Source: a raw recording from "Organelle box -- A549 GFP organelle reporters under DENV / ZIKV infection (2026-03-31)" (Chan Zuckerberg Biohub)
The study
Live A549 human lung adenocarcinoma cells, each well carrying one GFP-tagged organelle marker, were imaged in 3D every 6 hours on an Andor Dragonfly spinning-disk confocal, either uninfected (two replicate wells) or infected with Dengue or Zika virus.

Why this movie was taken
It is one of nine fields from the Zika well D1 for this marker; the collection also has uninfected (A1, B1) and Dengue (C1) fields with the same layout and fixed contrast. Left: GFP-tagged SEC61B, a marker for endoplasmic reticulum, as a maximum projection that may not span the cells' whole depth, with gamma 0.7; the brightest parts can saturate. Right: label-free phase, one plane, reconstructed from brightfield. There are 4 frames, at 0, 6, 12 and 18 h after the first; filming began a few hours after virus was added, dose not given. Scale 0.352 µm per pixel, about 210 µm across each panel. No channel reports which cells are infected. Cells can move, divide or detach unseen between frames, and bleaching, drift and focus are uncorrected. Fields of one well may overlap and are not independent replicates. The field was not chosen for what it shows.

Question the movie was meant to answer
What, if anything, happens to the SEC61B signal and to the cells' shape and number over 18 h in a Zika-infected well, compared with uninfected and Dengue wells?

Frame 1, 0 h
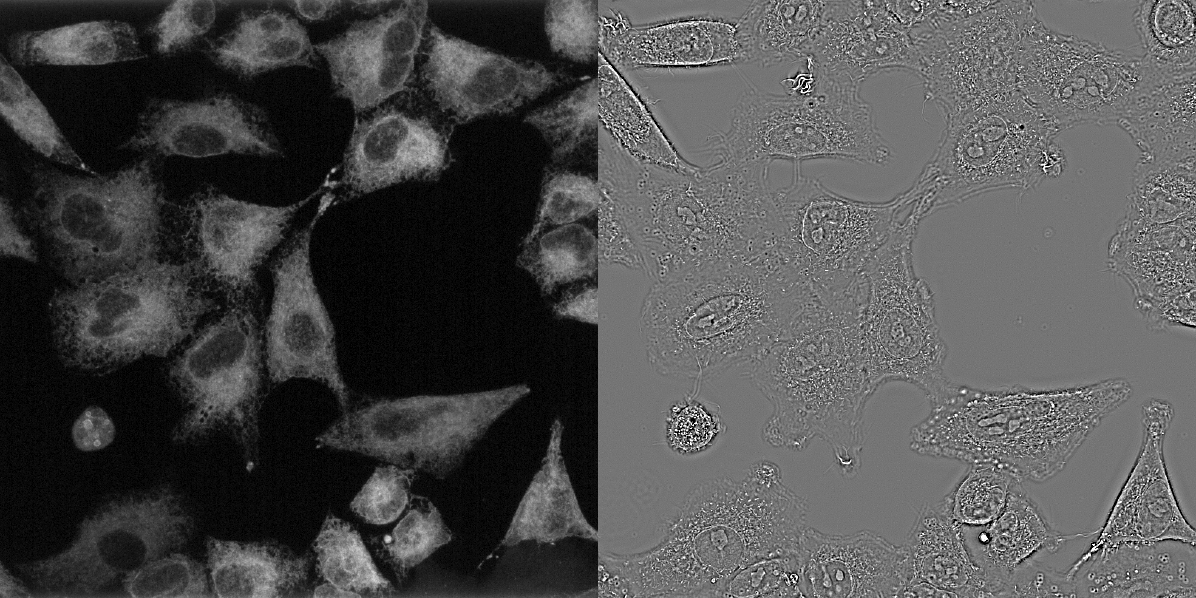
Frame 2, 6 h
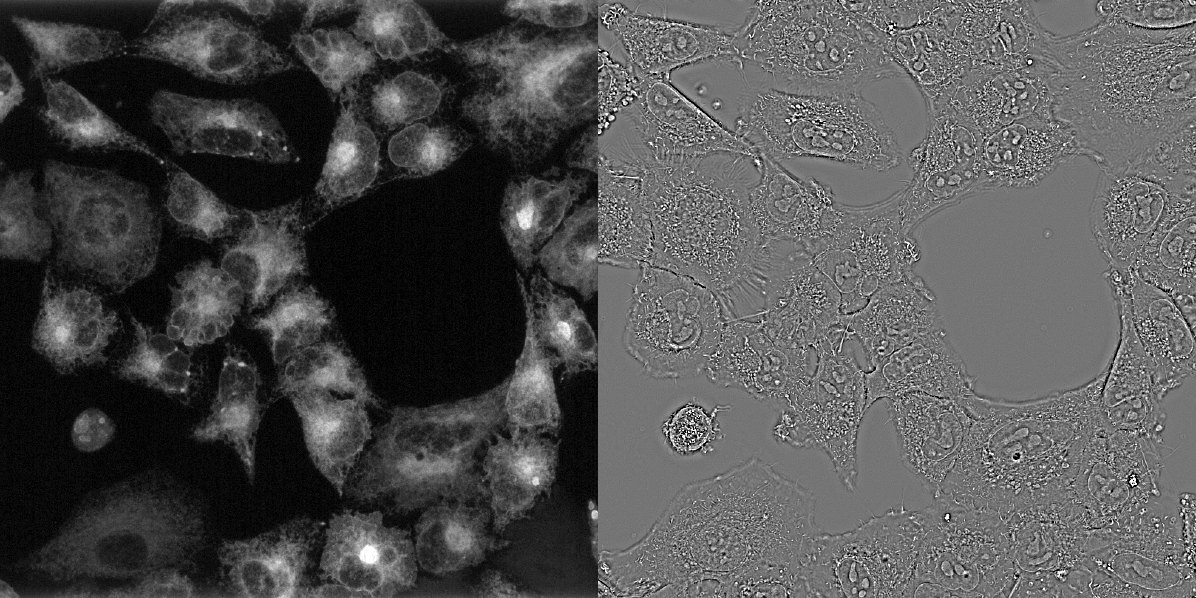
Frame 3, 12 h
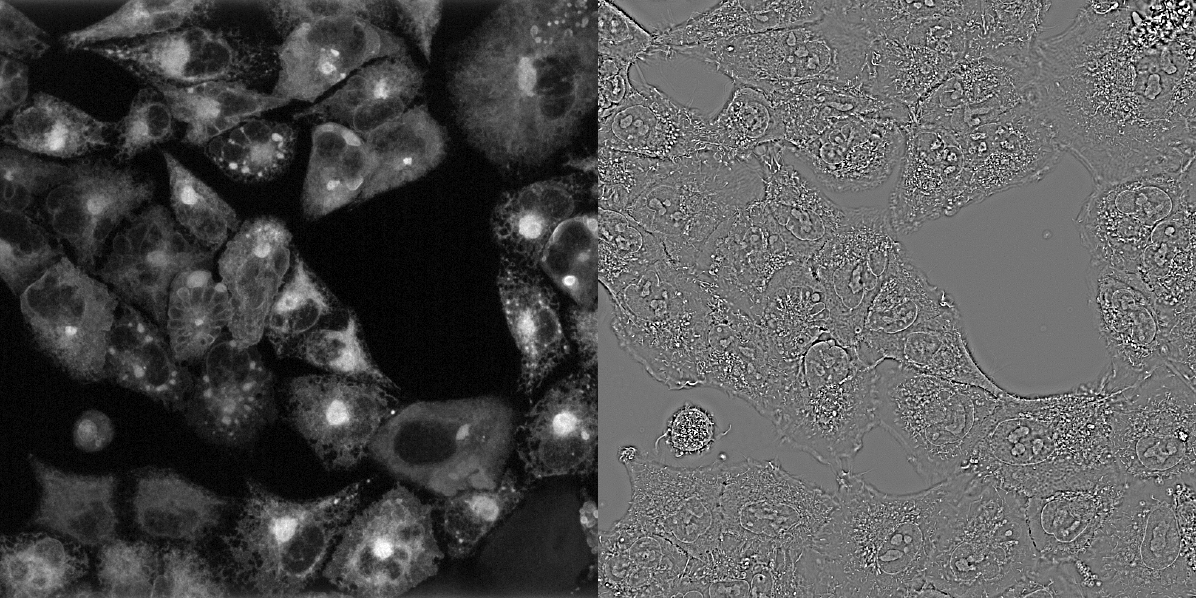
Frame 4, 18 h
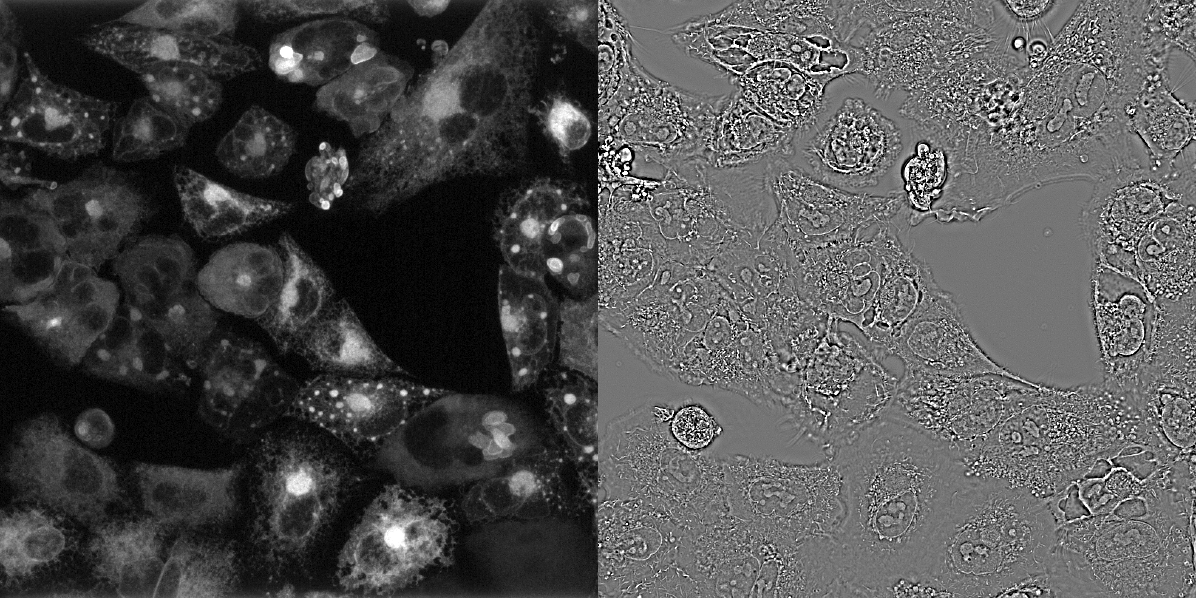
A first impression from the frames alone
A cell appears to pass from reticular ER to smooth signal without first forming a compact mass. At 6 h the cell here has fine fibrillar ER with a broad central band and no bright compact patch. At 12 h the best positional match has smooth SEC61B around a sharply dark nucleus, with one small inclusion. If it is the same cell, the smooth state is a separate branch and not a late stage of the mass-forming route. One reading is ER broken into fine vesicles or packed sheets. A second rests on SEC61B being tail-anchored and inserted after translation: if insertion failed or the ER was saturated, reporter bound to chaperones could look smooth yet be too bulky to enter the nucleus. A dark nucleus therefore does not fully exclude non-membrane reporter, as the earlier note implied. Both readings are inference.

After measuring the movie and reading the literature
Smooth ER look may also follow ER clumping
In a Zika-exposed well, 4 of 4 hand-picked, position-matched lung cells looked smoother in their ER label with time, and 2 of those 4 had a compact ER clump beforehand, so the smooth look is not shown to be a separate route.

The decisive tests for a separate branch, dense tracking, raw z-stacks and an infection marker, are not available. What follows compares appearances 6 h apart in four hand-picked cells of one Zika well.

The first reader's cell can be matched: its nucleus shifts about 2 µm between 6 and 12 h under the same gap edge. By eye, fine fibrillar ER gives way to an even signal around a dark nucleus. The numbers are weaker. Texture CV falls from 0.110 to 0.084, but uninfected flat cells give 0.083-0.097, and the cell was as fine at 0 h. Its rim index is within or near the uninfected range throughout. Only nuclear darkness at 12 h (ratio 0.27, against 0.42-0.59 in four uninfected cells) stands out.

'Without first forming a compact mass' needs a qualifier. The 6 h band is broad, 188 µm² at half maximum against 57-87 µm² for five compact masses, with a lower peak ratio (2.2 against 3.0-3.7). Yet 24% of the cell's signal lay above twice its median, near the 31% and 34% of two mass-bearing cells. Signal was gathered, just not compactly.

Two of four tracked cells looked smooth after a compact mass. The better one, in ZIKV_4, is matched at 1.3 µm and its concentrated share falls from 34% to 6%, with CV 0.213 to 0.069. The other, in ZIKV_2, is weaker: nuclear shift 11.5 µm, share 31% to 19%, and finest-band texture barely changed. The remaining two, the main cell and one ZIKV_2 cell, showed no compact mass when sampled, so a second route remains possible. The smooth state is thus not shown to exclude the mass-forming route, and a brief mass could be missed.

Maximum projection could itself produce part of the smoothness if a cell thickens. Reticular neighbours in the same frame (CV 0.155, 0.181) argue against a field-wide focus loss, not against thickening of one cell. No comparable smooth cell with inclusions was seen in two uninfected fields; the one Dengue field had a few fairly smooth cells. This is not a census.

The cause and material are untested. Packed or fragmented membrane is my inference; failed insertion is disfavoured by Sec61β's reported tolerance of TRC40 loss. The nearest opened paper, PMC10754076, reports perinuclear convergence of ER in Zika-infected cells. Left as possibly new is the later smooth state, after a short, abstract-based search. The dataset has no paper.

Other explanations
1. Separate branch, smooth without a mass: about 20%. For: 2 of 4 tracks (A, B). Against: 6 h gaps, A's concentrated band, and 2 of 4 tracks (C, D) smooth after a mass.

2. Wrong match for A: about 10%. Shape and nucleoli changed, but nuclear shift is 2 µm and the nucleus is unusually large.

3. Projection, thickness or focus as main cause: about 20%. The GFP is a maximum projection, so a thicker cell, or ER layers overlapping in z, would look smoother, and a range that misses part of the cell could drop detail. For: A at 0 h and flat uninfected cells give similar texture. Against: reticular neighbours in the same frame (CV 0.155, 0.181) and the nuclear ratio of 0.27. Not testable without the z-stack.

4. Failed insertion, chaperone-bound reporter: about 5%, untested. Loss of TRC40 or WRB did not lower Sec61β, and its localisation looked unperturbed in the TRC40 knockout (PMC5702047).

5. Free GFP fragment: unlikely, as it should fill the nucleus (inference); A's ratio is 0.27.

6. Low-expressing or autofluorescent cell: rejected for A, which was brighter and fibrillar earlier. A dimly labelled cell in the main field at 12 h, without inclusions, is equally smooth (CV 0.082), so smoothness alone is not specific.

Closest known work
NEAREST, PMC10754076, passages opened: live ER imaging of Zika-infected cells from 16 hpi; ER clusters grow, merge and converge into perinuclear main replication compartments holding about 50% of ER. Same: perinuclear gathering of ER. Differs: the passages read do not describe a later smooth, dark-nucleus state. What may be left as new is only that later state, and its possible arrival with or without a compact mass.

PMC7708840, passages opened: fixed U87 cells, Sec61β-GFP or ERmoxGFP; Zika induces a dense crescent-like central tubular matrix. Same: reporter type and a broad central dense zone, like A's band. Differs: fixed at 48 h, no per-cell sequence.

PMC5702047, passages opened: Sec61β tolerates TRC40 loss; bears on rival 4 only.

Titles and openings only: PMC8699624, toroidal Zika viroplasm; PMC2668765, ER fission into vesicles in glutamate-stimulated neurons; PMC2737311, calnexin-induced organised smooth ER.

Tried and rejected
- Whole-field low-texture fraction: did not separate wells; un1_5 had 0.56-0.67 of patches below CV 0.06, because dim structureless and flat cells dominate. Counts against texture as a marker.
- Hand-placed multi-band patches: some on edges or thin regions; two of four 12 h patches in A unusable.
- Rim index: informative in B, C and D, not in A.
- Band/peripheral cytoplasm 4.1: flattered by thin lamella; peak/ring 2.2 preferred.
- Unequal-radius mass loss for D: replaced by equal radius.
- A's own local excess: 100,000 to 48,000, but at a different place in the cell.
- Saturation at most 0.1% of main-movie pixels. Phase fine detail did not fall with time, only indirect for GFP focus.
- ROIs and tracks drawn by hand, one analyst, not blind, chosen because they looked smooth. 2 uninfected and 1 Dengue field examined. Search quota ended before a last query.

